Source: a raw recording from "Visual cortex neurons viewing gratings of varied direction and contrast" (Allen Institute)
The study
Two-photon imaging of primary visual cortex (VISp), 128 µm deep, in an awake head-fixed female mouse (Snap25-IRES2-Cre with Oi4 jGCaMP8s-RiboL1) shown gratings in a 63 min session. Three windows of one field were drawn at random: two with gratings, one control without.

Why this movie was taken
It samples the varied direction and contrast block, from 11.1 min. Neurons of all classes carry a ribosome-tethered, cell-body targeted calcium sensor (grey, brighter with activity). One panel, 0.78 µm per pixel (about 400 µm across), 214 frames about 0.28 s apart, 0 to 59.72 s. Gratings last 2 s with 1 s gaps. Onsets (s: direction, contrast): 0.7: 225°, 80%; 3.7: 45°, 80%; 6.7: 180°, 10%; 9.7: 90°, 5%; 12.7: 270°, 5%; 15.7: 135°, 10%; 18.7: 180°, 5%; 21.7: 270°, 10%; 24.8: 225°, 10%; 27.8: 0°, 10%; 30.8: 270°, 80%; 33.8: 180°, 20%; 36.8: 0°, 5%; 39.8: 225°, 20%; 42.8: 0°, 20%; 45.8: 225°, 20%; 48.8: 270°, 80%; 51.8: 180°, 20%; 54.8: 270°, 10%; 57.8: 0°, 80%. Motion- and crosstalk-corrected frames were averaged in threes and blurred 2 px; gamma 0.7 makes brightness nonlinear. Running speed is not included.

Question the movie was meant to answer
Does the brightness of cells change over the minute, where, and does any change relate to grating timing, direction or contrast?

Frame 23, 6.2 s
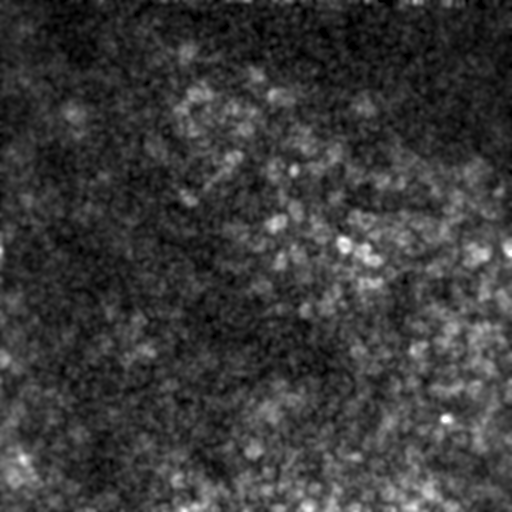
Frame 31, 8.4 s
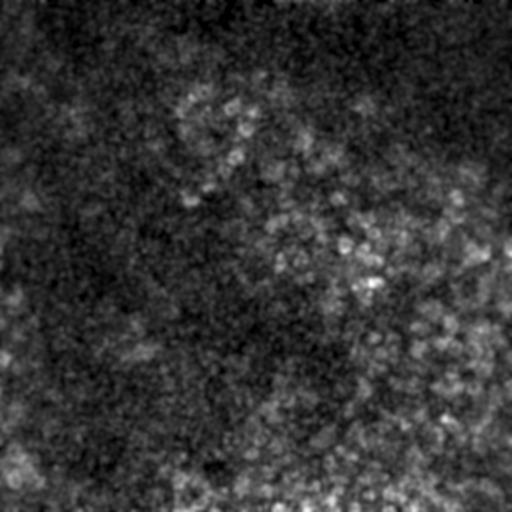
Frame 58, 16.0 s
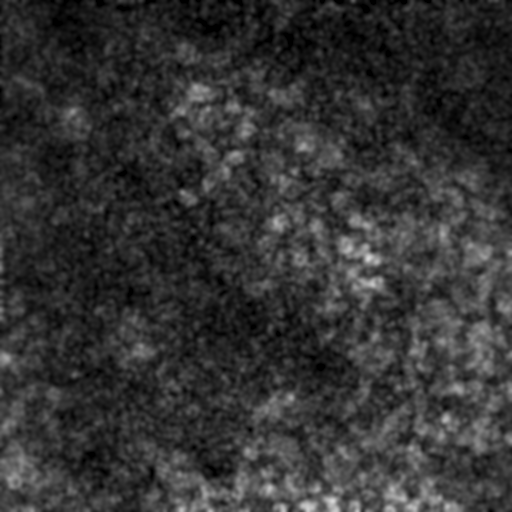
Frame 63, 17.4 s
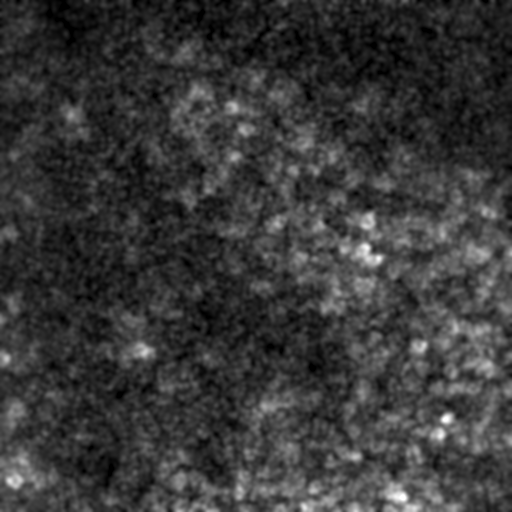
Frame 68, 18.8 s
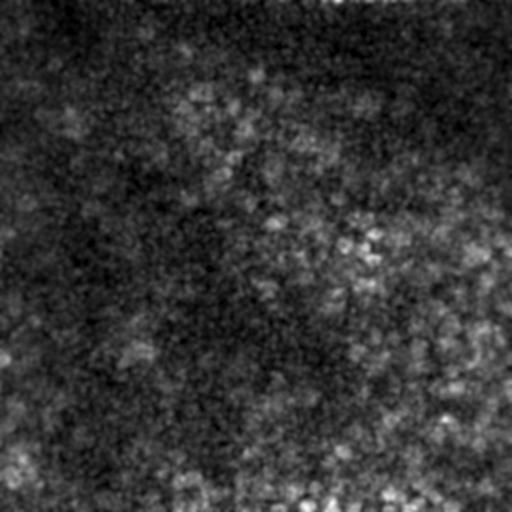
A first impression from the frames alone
A single neuron responds late, at one fixed delay, to 80% gratings of four directions. Seen: it flares 1.4-1.6 s into all five 80% gratings (2.2, 5.3, 32.2, 50.2, 59.2 s), which cover 225°, 45°, 270° and 0°. It does so less reliably at 20% and not clearly at 5-10%, with a few flares outside that delay. Established: V1 responses usually begin within tenths of a second, and a phase-driven cell follows grating phase at its receptive field. Inference: phase locking alone fits poorly, because opposite directions should give different delays unless the receptive field lies near the phase origin or a special phase point. A slow build-up, release from suppression, or a stimulus-linked eye or pupil movement could also give a delay that ignores direction.

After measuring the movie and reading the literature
One neuron often fires late after strong gratings
One cell in a mouse's visual cortex stayed quiet for about a second after strong striped patterns appeared and then flashed briefly near 1.5 seconds in six of seven showings, whichever way the stripes moved; why it does so is untested.

Tests that would decide the cause could not be run: the record has no pupil, eye, running, grating phase or temporal frequency data. What follows is what one cell did in two grating minutes and one control minute.

Neurons in mouse visual cortex usually answer a grating within tenths of a second (established knowledge). This cell, a ring-shaped soma at x=384, y=182 px, does not. In window 1 it stays at baseline for about 1.1 s and then flares briefly after 5 of 5 gratings of 80% contrast, at 1.41-1.65 s, and falls before the grating ends. It does so at 3 of 5 gratings of 20% and 0 of 10 weaker ones. It never flares early (0 of 20). The first reader's observation is right.

It is unlikely to be a lucky pick. No field-wide shift matched it at this delay among 276 regions. Allowing any delay, 1 of 206 shifts tied it, probably with the cell's own peaks. Image motion, neuropil and whole-field brightness do not account for it, and a neighbour's early response rules out a clock error. Frame averaging limits how tight the delay can be called, but cannot produce the lag.

The repeat is partial. In window 2, 29.5 minutes later, a 180° 80% grating gives the largest flare, at 1.4 s, but the other 80% trial fails, as do 7 of 8 at 40% and 3 of 4 at 20%. The held-out late response still exceeds chance, and does so more weakly without that one trial (p=0.033 at 40-80%). Contrast therefore helps but does not fix the response. The control minute has no flare.

A few other regions may share the delay: 10 of the 11 next-latest in window 1 lean late again in window 2. This did not hold at 20% in window 1 (p=0.30), and the across-field correlation at 40% alone is p=0.073. I treat it as a lead.

Cause is inference. Simple locking to a 1 Hz or faster drift would usually give an earlier peak; a slow build-up does not fit a brief burst; clear prior suppression is missing. Delayed recurrent or feedback drive is my first choice (42%), a movement or pupil change set off by the grating second (30%), phase third (20%).

Late-only firing in awake mouse V1 is in print: Funayama and colleagues report cells spiking 0.4-2 s after grating flashes, with late responses growing with contrast. What is left as new is a narrow burst within a 2 s drifting grating, in one cell.

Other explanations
1. Grating-triggered behaviour (eye, pupil, face, running) driving a few cells: about 30%. For: ignores direction, a few cells share the delay, unreliable, absent without gratings. Against: population mean barely rises (0.05 to 0.19), no image shift at peaks, tight delay. Untested.
2. Phase or position-dependent drive: about 20%. For: brief bursts; one peak is possible with slow drift, a special phase or a subthreshold first cycle. Against: 0 early hits in all trials, which argues against simple locking at 1 Hz or faster; 225° and 45° give 1.63 and 1.65 s. Temporal frequency and phase unknown.
3. Chance pick among many cells: about 5%. Against: field and delay nulls and partial held-out repeat.
4. Motion, neuropil, crosstalk or two overlapping cells: about 3%. Against: soma-shaped difference image, small shifts. The two sides of the soma co-vary at only r=0.63.

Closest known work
Nearest, opened: PMC4537103 (Funayama 2015). Awake mouse V1 L2/3; 36 of 76 cells counted as late-spiking (0.4-2 s) after 17-50 ms full-field grating flashes; late responses grow with contrast. Same: awake V1 upper layers, late-only firing, contrast dependence. Differs: brief flash, no evident late LFP for flashes over 200 ms, orientation-selective on average. Left as new: a narrow burst near 1.5 s during a 2 s drifting grating, in one cell.
PMC7591255 (passages read): 2 s gratings of varied direction and contrast; VIP cells prefer low contrast, SST high; no such burst in the passages read.
PMC13585280 (passages read): diverse V1 time courses to gratings; late bursts not singled out in the passages read.
PMC6098074 (passages read): calretinin cells; no such response in the passages read.
PMC13326863 (passages read): sound-triggered whisking at 67-100 ms, relevant to the behaviour rival.
Abstract only: PMC11039481 (illusory gratings, delayed V1 responses by feedback); PMC9534749 (saccade input to V1).

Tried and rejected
Onset clock error: another ROI responds early. Whole-field brightening or motion. Neuropil: weak ring correlation. Selection effect: field and delay nulls. Suppression then rebound: no consistent dip. Earlier grating cycle: 0 early hits. Monotonic contrast rule: not supported, 1 of 8 at 40%. Single-trial dependence of the window-2 repeat: weakened but not removed without the 180° trial.
Processing: averaging in threes and a 2 px blur set a 0.28 s grid and may make delays look tighter or bursts smoother, but cannot create a 1.5 s lag. Gamma changes amplitudes, not times. The window was drawn at random, but the cell was picked afterwards. Two grating minutes from a 63 min session may misstate reliability.

